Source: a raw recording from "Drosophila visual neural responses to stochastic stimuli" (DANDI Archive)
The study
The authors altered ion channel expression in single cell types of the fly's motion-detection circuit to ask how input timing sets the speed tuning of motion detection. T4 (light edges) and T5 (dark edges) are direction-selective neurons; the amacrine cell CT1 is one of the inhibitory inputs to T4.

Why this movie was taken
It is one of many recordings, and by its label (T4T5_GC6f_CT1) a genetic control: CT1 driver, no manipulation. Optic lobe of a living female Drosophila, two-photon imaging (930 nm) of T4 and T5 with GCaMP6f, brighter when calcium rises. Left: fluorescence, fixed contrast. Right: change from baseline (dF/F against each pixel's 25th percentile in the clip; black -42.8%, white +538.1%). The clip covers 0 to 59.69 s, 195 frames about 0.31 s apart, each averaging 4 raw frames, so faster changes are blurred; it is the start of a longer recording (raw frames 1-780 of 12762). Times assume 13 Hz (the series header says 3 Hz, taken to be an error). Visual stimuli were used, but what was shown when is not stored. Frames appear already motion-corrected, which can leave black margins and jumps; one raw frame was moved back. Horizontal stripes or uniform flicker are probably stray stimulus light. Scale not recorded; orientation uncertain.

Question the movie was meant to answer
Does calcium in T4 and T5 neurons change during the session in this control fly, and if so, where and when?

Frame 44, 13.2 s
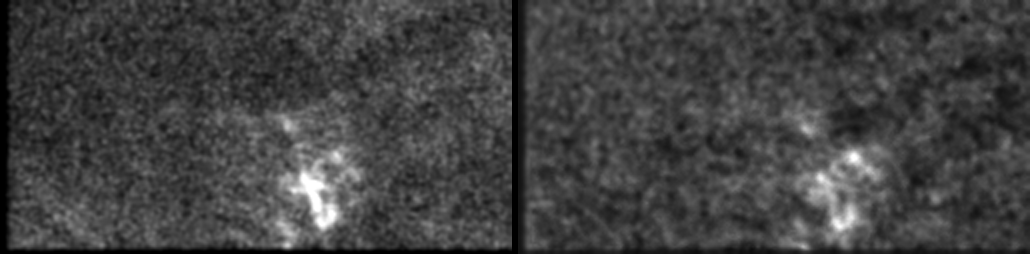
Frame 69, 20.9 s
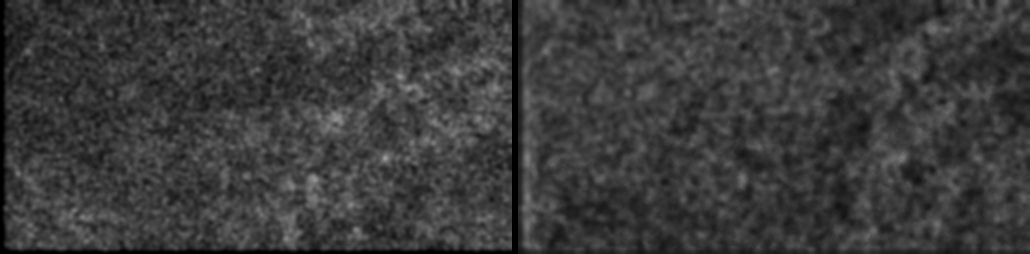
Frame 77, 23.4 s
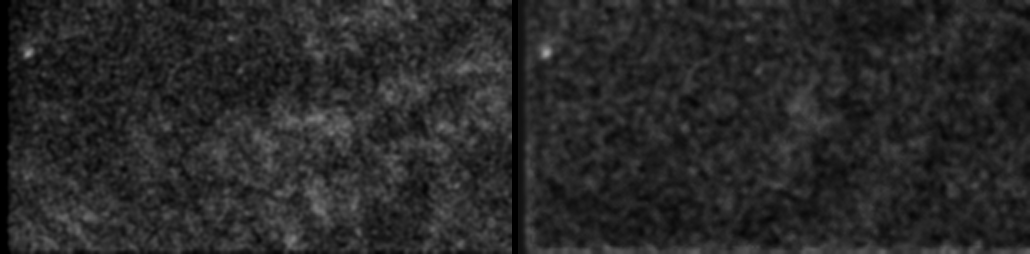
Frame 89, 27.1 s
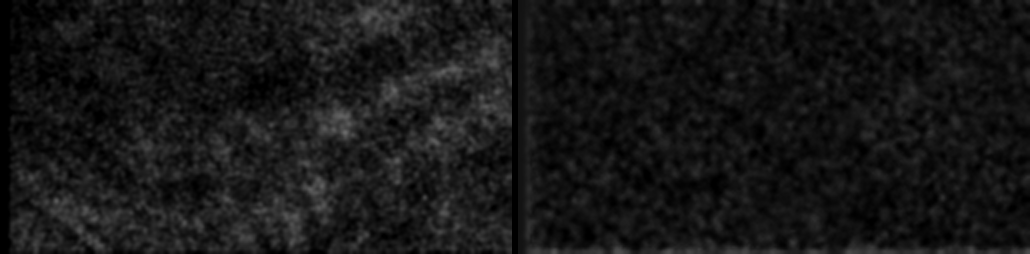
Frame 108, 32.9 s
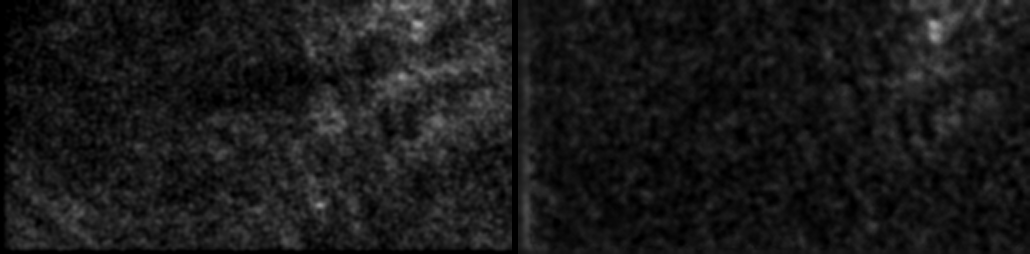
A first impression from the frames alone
Opposite wave directions light two offset strata of processes, each used by both a brightening and a dimming wave. The frames show that the strongest mid-field groups of the first and second waves (13.2 s and 25.5 s) lie close together near the field border. Those of the third and fourth waves (33.5-34.2 s and 45.8 s) lie in a separate row farther from that border. The offset is larger than the margin shifts. Waves in each direction share a stratum whether the background rises or falls, so position sorts with direction more than with contrast polarity. Established: T4 and T5 terminals with the same preferred direction share a lobula plate layer, whereas T4 and T5 dendrites lie in different neuropils. Inference: much of this plane may contain terminals from at least two layers, with T4 and T5 both visible. This goes beyond shared routes, because it suggests a layer boundary that could be drawn inside this plane. Brain movement and only two waves per direction limit it.

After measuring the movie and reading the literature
Opposite motion directions light neighbouring layers
In one fly's motion-detecting cells, four waves of calcium, two running each way, lit two neighbouring layers according to their direction and not to whether the scene was brightening or dimming, as the known layered map of motion direction predicts.

What drives these waves could not be tested: the stimulus log, T4-only or T5-only drivers and a counterstain are unavailable. What is seen is where the calcium rises.

T4 and T5 neurons report light and dark edges moving in one of four directions, and their axon terminals are sorted by direction into lobula plate layers. The first reader suspected two such layers in this control movie. In the middle of the field the pixels agree, for 4 of 4 travelling waves. Two run left to right and light a lower stratum; two run right to left and light an upper one about 30 half-resolution pixels away. Background brightens around waves one and three and dims around two and four, so each stratum is used in both phases. Same-direction maps correlate at 0.50 and 0.42, opposite-direction maps at -0.28 to -0.05. Without choosing a box, 4086 of 4825 selective pixels prefer one direction in both phases.

The separation is incomplete. Wave two lights the upper row at about 0.56 of its peak, wave three weakly lights the lower row, and on the right of the field opposite waves one and three correlate at 0.49. The 59.1 s group does not travel clearly.

Processing is an unlikely cause. Single stored frames, without projection or re-registration, show the same rows in 19 of 19 wave frames, and flanking texture stays within 2 pixels in 13 of 13. Averaging four frames could blur strata, not create them. Movement in depth was not measured directly.

Sorting repeats by overlap in 3 of 5 other flies; the Mi1 control is mixed (p 0.22, though 83% of selective pixels agree), and the tetanus-toxin fly does not show it. Opposite running was clear in only one repeat. Similar response times in the four non-toxin movies suggest a shared stimulus.

The best explanation is the known map: a light and a dark edge move one way, then the other, exciting T4 and T5 terminals in the layer for that direction. Response timing within the background change fits edges entering from opposite sides, by inference. Layers 1 and 2 are likely but unproven. Sorting of dendrites by polarity is not seen.

None of this is new biology. The nearest opened paper, PMC8769539, maps these terminals by layer with light and dark edges and the same indicator; PMC5582866 states the rule and PMC5047565 images it. The source paper could not be opened. What remains is a readable example of layers seen without the stimulus log.

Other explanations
1. Brain movement. Against: flanking texture aligns within 2 px in 13 of 13 single wave frames against an offset of about 30 px, and the lower row glows together with the upper during wave 3. Movement in depth was not measured directly; best r falls to 0.60 in some frames. About 3%.
2. Dendrites versus terminals, or T4 versus T5. Against: position should then sort by polarity, but each stratum is used on a rise and on a fall. Cell identity was not tested; peripheral patches and the right of the field may be dendrites or fibres. About 5% for the mid-field pair.
3. A different stimulus elevation for each direction, lighting different places in one layer. Against: the strata are offset across the line of travel while spanning much the same x. Needs the stimulus log. About 4%.
4. Chance, with two waves per direction. Against: p 0.004, and all 500 random boxes positive (overlapping boxes, not independent). Pixels are not independent either, so the 85% is descriptive.
5. Processing. Four-frame averaging blurs fast change and could merge, not create, separate strata; maximum projection is excluded by single stored frames. A 60 s excerpt limits the count to two waves per direction. Display clipping touches frames 110-113, affecting amplitude rather than position.

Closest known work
Nearest: PMC8769539 (opened, passages): GCaMP6f in T4/T5 terminals, ON and OFF edges, tuning by layers A-D, opposite tuning in adjacent layers, six groups. Nearly the same experiment with known stimuli.
PMC5582866 (opened, passages): states that T4 and T5 project by preferred direction to one of four layers, citing Maisak 2013. Same rule; known stimuli.
PMC5047565 (opened, passages): gratings in four directions light specific sublayers of T4/T5 terminals. Same kind of map; GCaMP5, gratings.
PMC10522332 (opened, passages): labels regions T4- or T5-dominant by light versus dark edges. Similar identification of regions; no layer map in the passages read.
Maisak et al. 2013 (not opened): known through citations in checks.
LEFT AS NEW: nothing in biology; only that the layers can be seen in these deposited clips without the stimulus log.

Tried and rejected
Whole-field correlations in other flies mix cell bodies, fibres and dendrites: opposite light-phase waves gave r 0.68 (rec_15983291) and 0.59 (rec_15983163). Band boxes were chosen by eye, so a box-free pixel test and random boxes were added. Random boxes: fraction above 0 was 0.97, 0.98 and 0.87 in the three repeats, 0.54 in rec_15983291, 0.05 in the TNT fly. The pixel threshold was inflated in rec_15982422 and the TNT fly because their 'quiet' windows contain activity. The 59.1 s group was tested as a fifth wave and dropped. The 18.5 s group (frames 57-63) resembles no wave over the whole field (|r| at most 0.10). Stored margin shifts were rejected as the cause of the offset.

